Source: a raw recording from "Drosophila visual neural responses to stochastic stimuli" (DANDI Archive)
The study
The authors image neurons of the motion-detection circuit in the optic lobe of living Drosophila during visual stimulation. They alter ion channel expression in single cell types to ask how the timing of excitatory and inhibitory inputs to the direction-selective T4 and T5 cells relates to the speed tuning of motion detection.

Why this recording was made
It is one of many in the collection, from a female control fly with no manipulation listed (Mi4_GC6f), a comparison for flies with altered channels. Two-photon imaging (930 nm excitation) shows Mi4 neurons, inhibitory medulla inputs to T4, expressing GCaMP6f (brighter when calcium rises). One fluorescence panel; scale not recorded; view may be rotated or mirrored. The clip covers 0 to 59.69 s in 195 frames, each averaging 4 raw frames (about 0.31 s per frame, assuming 13 Hz; the series header says 3 Hz, taken to be an error), so faster changes are blurred. It is an excerpt (raw frames 1425-2204 of 11369), apparently already motion-corrected, lightly smoothed, with one fixed contrast. The session used visual stimuli, but what was shown during this clip is not stored. Stripes or uniform flicker are probably stray stimulus light. The clip was not chosen for its content and may be uneventful.
Question for this movie: does Mi4 fluorescence change over the minute, and if so where, when and how uniformly across the labelled structures, as distinct from movement, noise or stray light?

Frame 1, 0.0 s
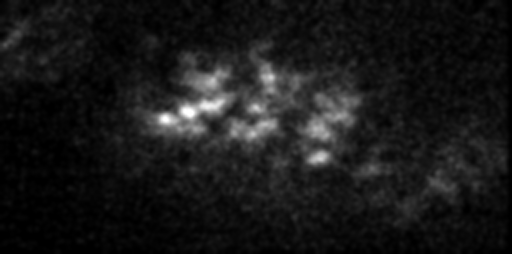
Mi4 neurons are columnar cells of the medulla, about one per column, so each samples roughly one point in visual space. From other work, they release GABA, respond to light increments with relatively slow, sustained depolarisation, and contact T4 dendrites in the deepest medulla layer, M10. There their delayed inhibition is offset in space from the faster excitation of Mi1 and Tm3, and that offset in position and timing helps make T4 direction-selective and sets its preferred speed. Calcium rises as Mi4 depolarises, so GCaMP6f gives a slowed readout of the signal reaching its output synapses. This control fly shows Mi4 with its normal channels, the reference for flies whose channel expression is altered.

In this frame the labelled arbors form a band of separate patches, with dark gaps between them, which fits repeated columnar arbors, probably in one or more medulla layers; individual cells and the layer cannot be assigned. A few compact varicosities are much brighter than the rest, and fainter arbors lie at either side. That unevenness may reflect resting calcium, stimulus-driven activity, GCaMP expression, or how much of each arbor lies in focus. One frame cannot separate these, so it serves as the baseline: activity should brighten and dim arbors that stay in place.

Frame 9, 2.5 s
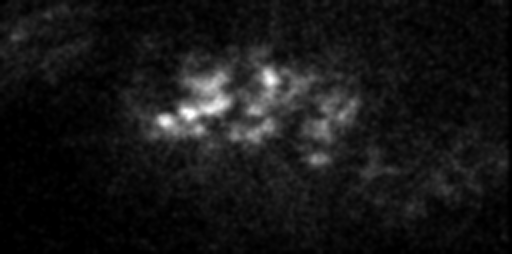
Mi4 calcium probably begins to diverge between neighbouring arbors near the end of this interval. Through about 1.8 s the arbors keep nearly the same relative brightness. By 2.2-2.5 s the upper mid-band arbor and the fainter arbor beside it have brightened by roughly a quarter. At 2.5 s the group at the opposite end, its isolated bright varicosity and the faint arbors beyond it have lost a quarter to a third of their signal. The brightest row gains only a few per cent. The arbors stay in place, and opposite changes at the same moment rule out a uniform rise in stray light or detector gain.

If this is activity, different columns are being driven differently: some Mi4 cells depolarise while others relax, as expected if light rises at some points in visual space and falls or stays dark at others. A change over a few hundred milliseconds suits Mi4's slow response plus GCaMP6f kinetics. A slight tilt of the tissue through focus could also brighten one part and dim another, so whether the pattern reverses or repeats will matter.

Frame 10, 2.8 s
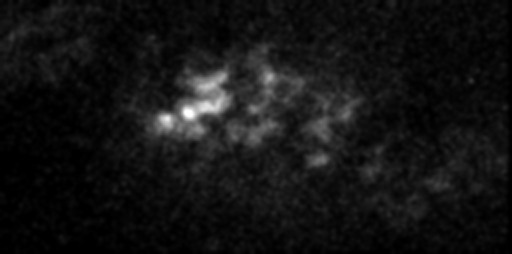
Mi4 calcium probably falls across the middle and opposite end of the band together, while the brightest row of arbors stays elevated. Within one 0.3 s frame the upper mid-band arbor that had just brightened loses about 40% of its signal, and the central varicosity and lower mid-band arbor lose roughly a quarter to a third. The opposite group and its isolated varicosity, already falling, drop by a further fifth or more. The row dips by less than a tenth, so a drop in overall gain or a uniform loss of light does not explain the change.

If this is activity, the upper mid-band columns had a brief depolarisation that is now ending, and most columns outside the row lose drive at nearly the same time, so inhibition onto T4 would continue mainly from the row. A fall this quick is possible for GCaMP6f as calcium is cleared, though short for Mi4's usually sustained response.

The opposite end falls further as the middle dims, which argues against the tissue simply tilting back. A focus shift that affects everything outside the row remains possible. A repeat in the same arbors would favour calcium.

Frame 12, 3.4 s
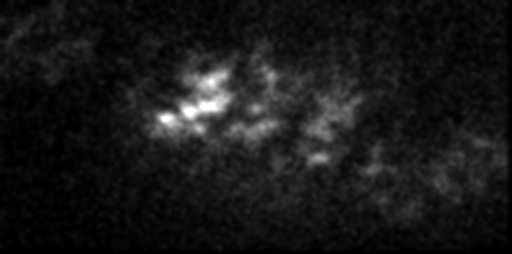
Mi4 calcium probably rebounds across most of the band, and only the upper mid-band arbor stays low. The row's varicosities and upper patch brighten stepwise over 0.6 s, by about a fifth, to slightly above their level before the dip. The central varicosity and lower mid-band arbor regain about a quarter, and the opposite group and its isolated varicosity regain 40-50% of their lowest signal, though all of these remain below their starting level. The upper arbor fades slightly, so a general increase in gain or stray light does not account for everything.

If this is activity, many columns regain net excitation together after a brief loss, and the presumed result is more GABA released onto T4 dendrites across a broad part of visual space. The upper arbor's columns would be the exception, their transient having ended.

The quick recovery of the opposite end allows the dip to be partly movement, because tissue that slips out of focus and returns would also dim and recover. However, the upper mid-band arbor does not return with its neighbours, which a simple return to the earlier focus would not explain.

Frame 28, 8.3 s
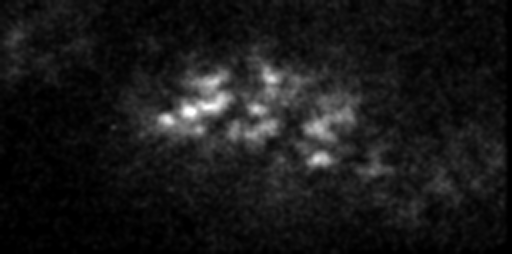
Mi4 calcium probably shifts from the brightest row toward the middle and opposite end of the band late in this interval. The row and its upper patch stay high until about 7.4 s, then fall by 8.3 s, while the upper mid-band arbor, the central varicosity and the opposite group with its isolated varicosity end brighter than at 3.4 s. Opposite changes among arbors that stay in place again argue against a uniform change in light. If this is activity, the row's columns are losing drive as the others gain it, so GABA release onto T4 would shift to a different part of visual space. The row's rise lasted about four seconds, which suits Mi4's sustained signalling.

The path is uneven. The middle, the opposite group and its isolated varicosity brighten near 4.6-4.9 s. The central varicosity and lower arbor then fade to a low near 6.5 s. At that moment the isolated varicosity and the arbors beyond it dip too, while the row does not change. This repeats the pattern at 2.8 s: structures outside the row fall together and the row is spared. Shared input to those columns could cause it, but so could a slight movement affecting that side.

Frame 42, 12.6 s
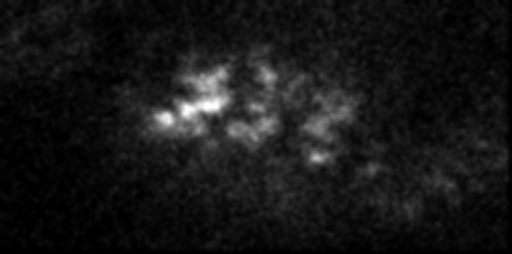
Mi4 calcium probably rises to a peak in the middle of the band and then swings back toward the brightest row. The upper mid-band arbor and the central varicosity climb to about 10.2 s, hold most of that signal through 11.1-11.4 s, then fade by 12.6 s along with the group at the opposite end. The row does not simply mirror them. It is low at 8.6-9.2 s, flashes brighter for one frame at 10.5 s while the isolated varicosity is also bright, is low again at 11.4-12.0 s, and recovers alone by 12.6 s. If this is activity, the columns share some drive but also receive separate input, so inhibition onto T4 would rise and fall by location. The rise and hold over about three seconds suit Mi4's sustained response.

The lower mid-band arbor keeps most of its signal as the central varicosity just above it fades, so the change is local. However, the row's upper patch fills out again much as it did at 3.4 s. Tissue rocking between two focal positions could produce that recurring pattern, so repetition alone supports calcium less than I suggested earlier.

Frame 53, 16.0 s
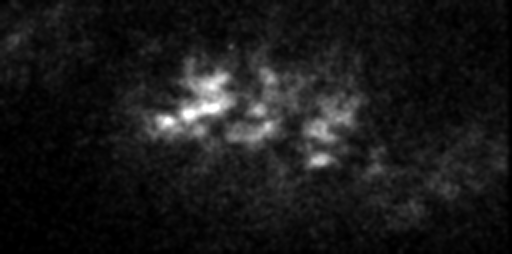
Mi4 calcium probably declines in the upper mid-band arbor over about 2.5 s, while the rest of the band shows no clear lasting redistribution. That arbor recovers at 12.9 s, then fades by almost half to 15.4 s and regains only part of this by 16.0 s. The brightest row stays the strongest part of the band, and its varicosities keep their order. If that level reflects calcium, these terminals hold a fairly steady elevation, which suits Mi4's sustained signalling, though higher GCaMP content or better focus would look the same.

The other arbors fluctuate around their levels. The isolated varicosity and its neighbouring group regain signal by 12.9-13.2 s, fade by 15.4 s and brighten again at 16.0 s, so the swing toward the row at 12.6 s was partly a brief dip at the other end rather than a lasting shift.

At 15.4 s the mid-band and the opposite end are dim and the row's upper patch has slipped below its recent level. All recover together at 16.0 s. Shared drive could do this, but so could a brief focus or brightness change. The slower fade of the upper arbor is harder to explain by common brightness, because the row and its patch do not decline with it.

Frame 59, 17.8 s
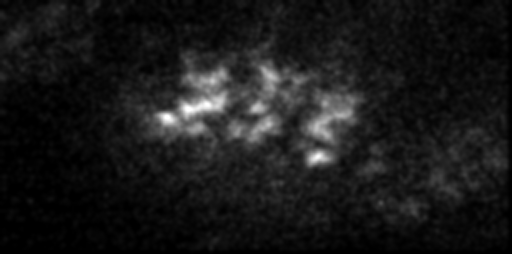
Mi4 calcium probably shifts again from the brightest row toward the middle and opposite end of the band, this time over about a second. The row's long varicosity and upper patch are strong at 16.6-16.9 s, then fade, the patch most clearly, by 17.8 s. The isolated varicosity dips at 16.3 s and climbs through 17.2-17.8 s, while the upper mid-band arbor brightens from 16.6 s onward. The row's end varicosity stays bright, so the decline does not involve every terminal there equally.

This resembles the shift at 8.3 s. If it is activity, the row's columns are losing drive as others gain it, and the gradual change suits Mi4's slow response and GCaMP6f better than the single-frame flickers do. However, the band as a whole has moved slightly by 17.8 s, so the arbors are not perfectly stationary as I implied earlier, and an accompanying focus change could produce the same exchange.

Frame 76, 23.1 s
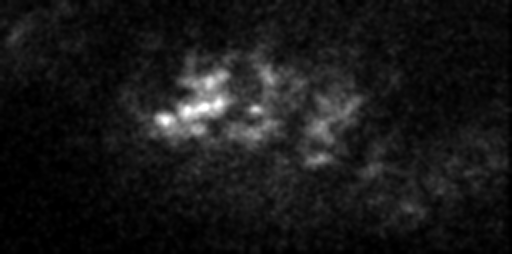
Mi4 calcium probably falls in most arbors outside the brightest row late in this interval, after several seconds of slow easing. The isolated varicosity falls below its 17.8 s peak by 18.8 s and then stays intermediate, so the shift I described at 17.8 s was short-lived. The row is slightly low from 20 to 21.8 s. At 22.2 s the opposite group, its isolated varicosity, the arbor beyond it and the upper mid-band arbor brighten together. By 23.1 s the isolated varicosity has lost over a third of that signal, the opposite group and upper mid-band arbor about a quarter, and the lower mid-band arbor less. The row's varicosities meanwhile gain only a few per cent.

If this is activity, most columns outside the row lose drive within about a second, which would relieve their T4 targets of inhibition as GABA release continues from the row. The central varicosity falls only slightly as its neighbours fade, the reverse of 12.6 s, when it faded and the lower arbor held. One repeated tilt would not easily explain both patterns. The row scarcely brightens, so this is a loss elsewhere more than a transfer to the row, although a focus change may still contribute.

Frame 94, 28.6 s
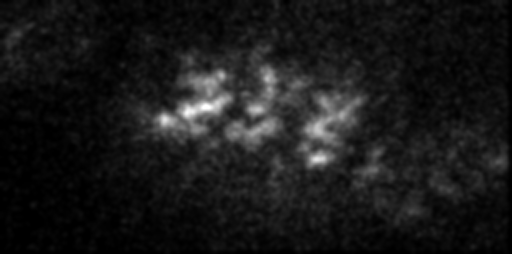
Mi4 calcium probably shifts from the brightest row toward the opposite end and then the middle, mostly between 26.8 and 28.6 s. Until then the row and its upper patch stay strong, peaking near 24.0 s. The isolated varicosity recovers by 25.2 s, together with the upper mid-band arbor, but is dim again, with its group, at 26.8 s. It then brightens sharply within about 0.6 s and its group follows over the next second. The row, especially its patch, steps down at 27.7 s and stays lower. The central varicosity and upper mid-band arbor rise later, by 28.3-28.6 s, and the lower mid-band arbor changes less.

If this is activity, inhibition onto T4 moves back to columns that had lost drive, and the rise within a second suits GCaMP6f. This is the same exchange as at 8.3 and 17.8 s, so rocking through focus remains possible. However, the isolated varicosity keeps its size as it brightens, and the row falls after that end has risen, which a single rigid tilt would not easily produce. The central varicosity had already faded by 24.0 s, so its brightness at 23.1 s was weaker evidence against tilt than I suggested.

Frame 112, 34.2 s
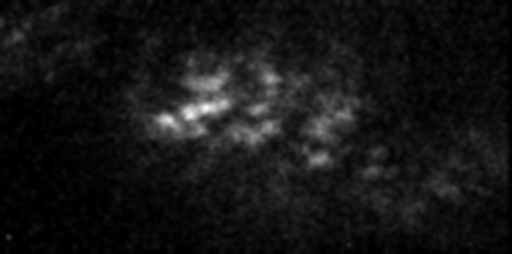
Mi4 calcium probably passes from the opposite end to the middle of the band and then declines in both. The opposite group and its isolated varicosity are still bright at 29.5 s, then weaken unevenly over about four seconds and are low by 33.2-34.2 s. Meanwhile the whole mid-band rises: the central varicosity, the upper arbor and the lower arbor all peak near 30.8-31.7 s, when the opposite group is already past its maximum, and then fade as well. The row is weakest at 30.2-30.5 s and recovers only partly, remaining the brightest structure but below its earlier level. At 34.2 s nearly every arbor is dim at once, so that last frame may exaggerate the decline.

If this is activity, columns gain and lose drive in sequence, and the gradual course suits Mi4's slow depolarisation and relaxation, so inhibition of T4 would peak at different times in different parts of visual space. A slow drift through focus could also bring the mid-band into best focus partway through. However, the opposite branches keep their pattern and contrast as they dim, which gives no positive sign of defocus.

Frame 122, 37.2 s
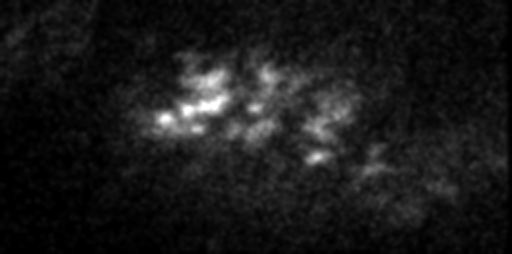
Mi4 calcium shows no lasting redistribution here, but the arbors that usually trade signal now tend to rise and fall together. The brightest row and its upper patch strengthen by 34.8-35.1 s, the isolated varicosity at the opposite end brightens with them, and all three are weaker by 36.6 s. The middle of the band follows a different course: the central varicosity and upper mid-band arbor are faint around 35.1-35.7 s and recover from 36.3 s. At 37.2 s nearly all of these arbors are bright at once, while the lower mid-band arbor is not.

If this is activity, distant columns may briefly share drive, as a stimulus covering much of the visual field would produce, so GABA release onto T4 would rise more widely. The exchange between row and opposite end is therefore not a fixed antagonism, and a simple tilt cannot explain every fluctuation. However, the joint rise rests on a single frame in which several varicosities also look more compact, so better focus or a momentary brightness change remains likely.

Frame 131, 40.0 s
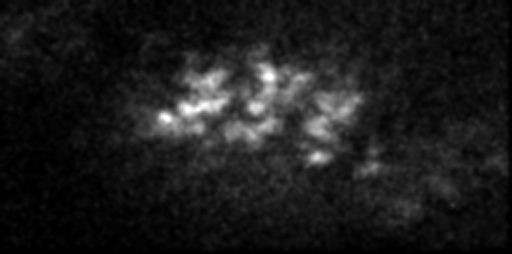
Mi4 calcium probably rises through the middle of the band to a strong peak by the end of this interval. The upper mid-band arbor and the fainter arbor beside it step up at 37.8 s, hold that level, then climb again to end about 40% or more above 37.2 s. The central varicosity rises with the first step and climbs from 39.1 s, also ending about 40% brighter, and the lower arbor gains about a quarter. The opposite group joins late, from 39.7 s, while its isolated varicosity hardly changes. The row dims near 38.2-38.5 s, is bright at 39.1-39.4 s and settles to an intermediate level at 40.0 s.

If this is activity, the mid-band columns gain drive over two to three seconds and inhibition onto T4 grows in that part of visual space, a pace that fits Mi4's slow, sustained response. The row and mid-band are bright together at 39.4 s, so the mid-band does not simply gain what the row loses. Refocusing remains possible. However, the isolated varicosity stays nearly constant while the group beside it brightens, so a focus change would have to affect close neighbours unequally.

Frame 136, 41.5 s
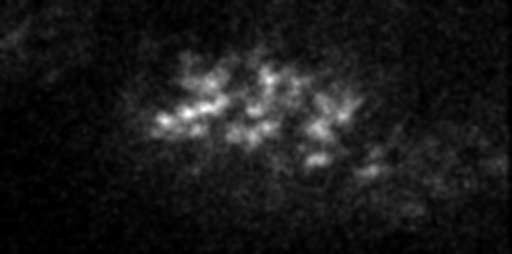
Mi4 calcium probably eases across much of the band over about 1.5 s, so the peak described at 40.0 s was brief. The upper mid-band arbor is still strong at 40.3 s, falls at 40.6 s and ends about a fifth lower, though still above its usual level. The central varicosity falls over the same period and to a similar degree. The opposite group peaks at 40.3 s and then loses about a sixth, and the brightest row also slips by about a tenth. The isolated varicosity changes little, and the nearest arbor beyond it brightens, so a general loss of light is unlikely to explain everything.

If this is activity, several groups of columns lose drive together, and a decay over roughly a second is compatible with GCaMP6f and Mi4's slow relaxation. Inhibition of T4 would then weaken over a broad area rather than in the mid-band alone. The order of the mid-band arbors cannot be resolved, because any difference is within frame-to-frame flicker. The arbors barely move sideways, though a small focus shift could still contribute.

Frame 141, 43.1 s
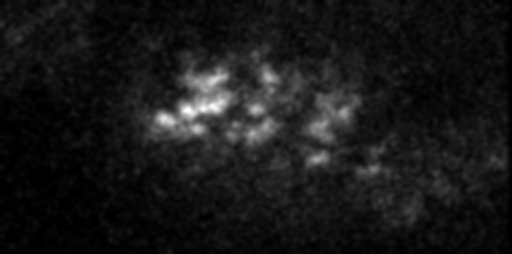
Mi4 calcium probably rises briefly in the brightest row and middle of the band, then falls in the middle and opposite end. At 42.2-42.5 s the row's long varicosity and upper patch are about a quarter brighter than at 41.5 s. The upper mid-band arbor, central varicosity and nearest outer arbor brighten with them. By 43.1 s the row has given back more than half of its gain but stays slightly above where it began. The upper mid-band arbor has lost about a third of its peak signal, and the central varicosity and lower arbor about a fifth. The opposite group weakens throughout, and its isolated varicosity follows by a similar amount from 42.8 s.

If this is activity, row and mid-band columns share a brief drive that the opposite group lacks, after which inhibition onto T4 eases everywhere except the row. The joint rise spans only two frames, so a momentary focus or brightness change could contribute. The opposite group's decline against that rise is harder to explain by brightness alone, and rocking through focus would have to move the row and middle one way and the opposite end the other.

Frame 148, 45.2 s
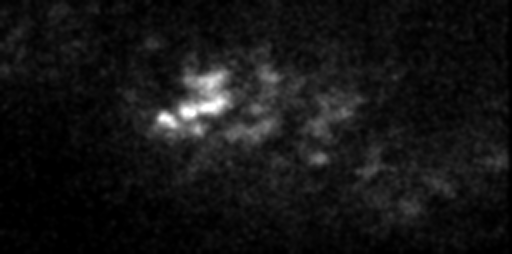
Mi4 calcium probably falls across the middle and opposite end of the band over about 1.5 s, leaving the brightest row dominant. The central varicosity and lower mid-band arbor are strongest at 43.7-44.0 s, then fade stepwise from 44.3 to 45.2 s, the central varicosity losing almost half its signal. The opposite group and its isolated varicosity fall by about 40% over the same time, and the upper mid-band arbor flickers before settling low. The row dips at 43.7 s but is bright again by 44.9-45.2 s, so bleaching or a general loss of light is unlikely.

If this is activity, many columns lose drive together and relax at a pace that suits Mi4 and GCaMP6f, easing inhibition of T4 there while GABA release continues from the row. The loss resembles that at 23.1 s, but now includes the central varicosity, and like the dip at 2.8 s it spares only the row. The faint arbors beyond the opposite group dim by about a fifth too, so the fall reaches well past the band. A shared loss of drive across that part of visual space would do this, and so would a movement that takes the whole non-row side out of focus.

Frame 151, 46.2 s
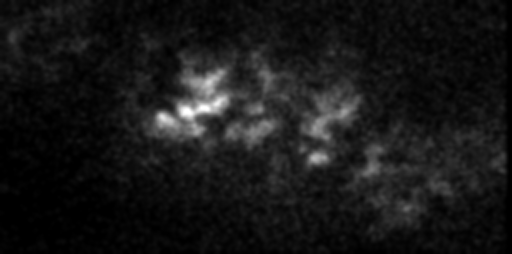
Mi4 calcium probably rises again at the opposite end of the band, recovering within a second much of the fall described at 45.2 s. The isolated varicosity and the branches of its neighbouring group brighten together from 45.5 s and by 46.2 s have regained more than half of their lowest signal. The nearest faint arbor beyond them strengthens even more, and the more distant ones rise too. Meanwhile the brightest row and its upper patch weaken by about a tenth but remain strongest, so a uniform increase in light is unlikely.

The middle takes little part: the upper mid-band arbor becomes fainter, while the central varicosity and lower arbor gain only slightly. If this is activity, Mi4 cells serving the opposite end and beyond regain drive and release more GABA onto T4, without the mid-band recruitment suggested at 40.0 s.

However, opposite changes at the two ends around a nearly steady middle are what a slight tilt would produce, so this interval alone does not favour calcium.

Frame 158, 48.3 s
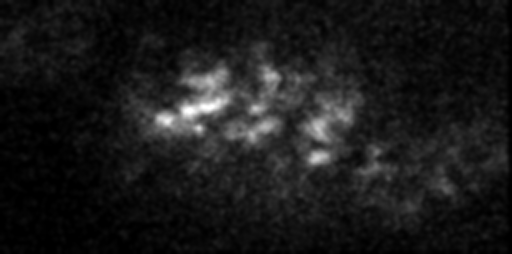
Mi4 calcium probably rises from the opposite end into the middle of the band, in two steps. The isolated varicosity first fades by 46.5-46.8 s, so the rise I described at 46.2 s was brief. It is bright again by 47.4 s and stays so. The mid-band follows by about a third of a second to half a second: the upper arbor, central varicosity and lower arbor are all at a minimum at 47.1 s, then climb, and the upper arbor more than doubles by 48.3 s. The brightest row changes little, while its upper patch weakens to 47.1-47.7 s and has recovered by 48.3 s, so a uniform gain in light is unlikely.

If this is activity, columns gain drive in sequence over about 1.5 s, and the gradual climb suits Mi4's slow depolarisation, spreading GABA release onto T4 across more of visual space. The outer arbors beyond the opposite group dip and rise with it, so the change extends past the band. The isolated varicosity keeps its size as it brightens, which gives no positive sign of refocusing, but a slow focus drift could still give the same order.

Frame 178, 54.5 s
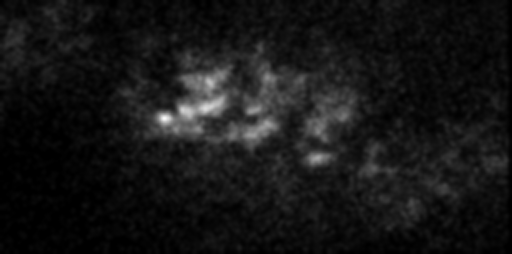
Mi4 calcium probably stays raised at the opposite end of the band for nearly four seconds, then falls there first and in the middle about a second later. The isolated varicosity and its group remain bright through 52.0 s, then drop within one to three frames and are low by 53.2 s. The mid-band does the reverse for a moment: the central varicosity, lower arbor and upper arbor reach their late peak at 52.6-52.9 s, just as the opposite end is falling, and dim together from 53.2-53.5 s. The lower arbor loses least. By 54.5 s the row's long varicosity has also weakened, yet its end varicosity stays bright, so a uniform loss of light is unlikely.

If this is activity, a held elevation followed by relaxation suits Mi4's sustained signalling, and inhibition onto T4 would ease first at one place and then at the next. The nearest outer arbor is strongest from 49.2 to 52.0 s and fades with the opposite group. The isolated varicosity keeps nearly the same size and the group its contrast as they dim, so nothing shows defocus directly, but a slow focus drift remains possible.

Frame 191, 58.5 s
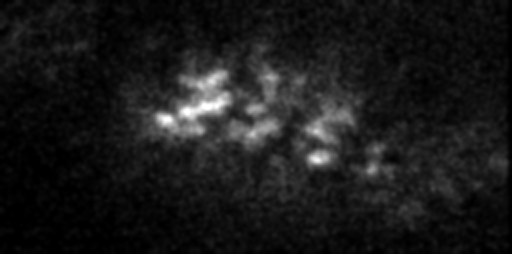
Mi4 calcium probably rises at the opposite end and in the middle of the band over about two seconds. The row's long varicosity recovers by 55.1 s, so its weakening at 54.5 s was brief. The isolated varicosity stays low through 56.9 s, then climbs by about 60% to 58.5 s, and its neighbouring group gains about a third. The central varicosity and lower arbor, lowest near 55-57 s, step up at 57.2 s and end about a third brighter. The upper mid-band arbor, weakest near 55.7 s, recovers earlier but unsteadily. The nearest outer arbor strengthens too.

If this is activity, most columns outside the row regain drive nearly together, at a pace that suits Mi4 and GCaMP6f, and GABA release onto T4 becomes more widespread. The row is not part of this slow rise: it is slightly low through 58.2 s and bright only in the single frame at 58.5 s, so its coincidence with the opposite end is weak evidence of shared drive. The isolated varicosity brightens without much change in size, which does not point to refocusing. With no recorded stimulus timing, these local changes cannot be firmly assigned to calcium.

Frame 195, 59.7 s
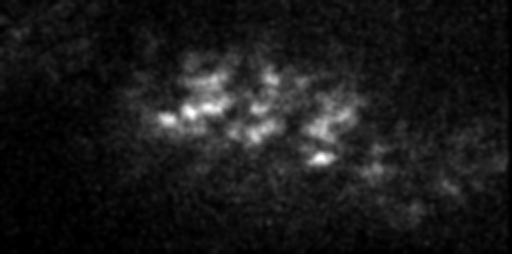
Mi4 calcium probably stays raised at the opposite end of the band while the brightest row returns from a one-frame rise. The row's upper patch and long varicosity, both bright at 58.5 s, drop together by about a sixth to a fifth by 58.8-59.4 s, close to their level just before, and recover only slightly. The isolated varicosity stays bright and is strongest at the end, its group strengthens from 59.1 s, and the nearest outer arbor remains strong, easing only in the last frame. The middle fluctuates without a clear trend. If this is activity, inhibition onto T4 persists at the opposite end, and the row shows no lasting loss of drive.

Over the minute, Mi4 fluorescence rises and falls over roughly one to five seconds in the middle and opposite end, while the row varies much less and follows its own course. There is no lasting uniform response, and the row declines by only about a twentieth. Stray light alone cannot produce these differences, but slight axial movement could contribute, so calcium signals remain probable in places rather than established.

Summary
Mi4 neurons are columnar medulla cells. From other work, they release GABA onto the base of T4 dendrites (PMC6338461), where slow, spatially offset inhibition helps set direction and speed tuning. GCaMP6f gives a slowed readout of their calcium. In this control fly, separate patches of Mi4 arbor stayed nearly in place for the minute, and one row of varicosities was usually the strongest. The middle and opposite end of the band waxed and waned together, mostly over one to five seconds. They were high near 9-11, 18, 29-31, 40 and 50-53 s and low near 3, 15, 24-27, 34-35, 45-47 and 55 s. The row varied about half as much and followed its own course. It was sometimes opposite to the far end, as at 8.3 and 27.7 s, but over the whole minute the two were uncorrelated. The fastest changes were falls that spared the row, at 2.5-2.8 s and 44.3-45.2 s. If these changes are calcium, inhibition onto T4 varied across visual space. Slight movement through focus could produce some of them.

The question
The movie answers this partly. Mi4 fluorescence does change, locally and unevenly. The clearest contrast is between 45.2 s, when the middle and opposite end are weak beside a strong row, and 59.7 s, when the isolated varicosity is about two and a half times as bright. The row ends only about a twentieth lower, so bleaching is slight, and there is no lasting uniform response. Uneven, sometimes opposite changes rule out uniform stray light as the sole cause. Noise explains many single-frame flickers, but not the multi-second swings shared by neighbouring arbors. Axial movement is not excluded. However, the isolated varicosity keeps the same size, and its group the same pattern and contrast, while their brightness changes by more than half, so there is no direct sign of defocus. Without stimulus timing, no change can be called a visual response.

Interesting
First, changes at the opposite end tend to come slightly before those in the middle, typically by about 0.3 s and by a second or more at 27-29 s and 52-54 s. Drive moving across neighbouring columns, such as a passing bright or dark edge, would do this, and a single rigid tilt would not easily do so. Confidence is low to moderate, since not every swing shows it. Recorded stimulus timing and a co-expressed red reference protein would test it.

Second, the middle of the band peaks every 8-13 s, about five times. A repeating stimulus, slow network drive or slow tissue movement could cause this. Confidence that it is a true rhythm is low, with so few and uneven cycles. The full session aligned to the stimulus would decide.

Third, one row stays brightest and steadiest. I am confident of the pattern but not its cause: higher resting calcium, more GCaMP, more arbor in focus or columns outside the stimulated area could explain it. Its brightest points reach the display ceiling, but its unsaturated upper patch is nearly as steady. Ratiometric imaging through depth, in darkness and under steady light, would help distinguish tonic calcium from labelling.

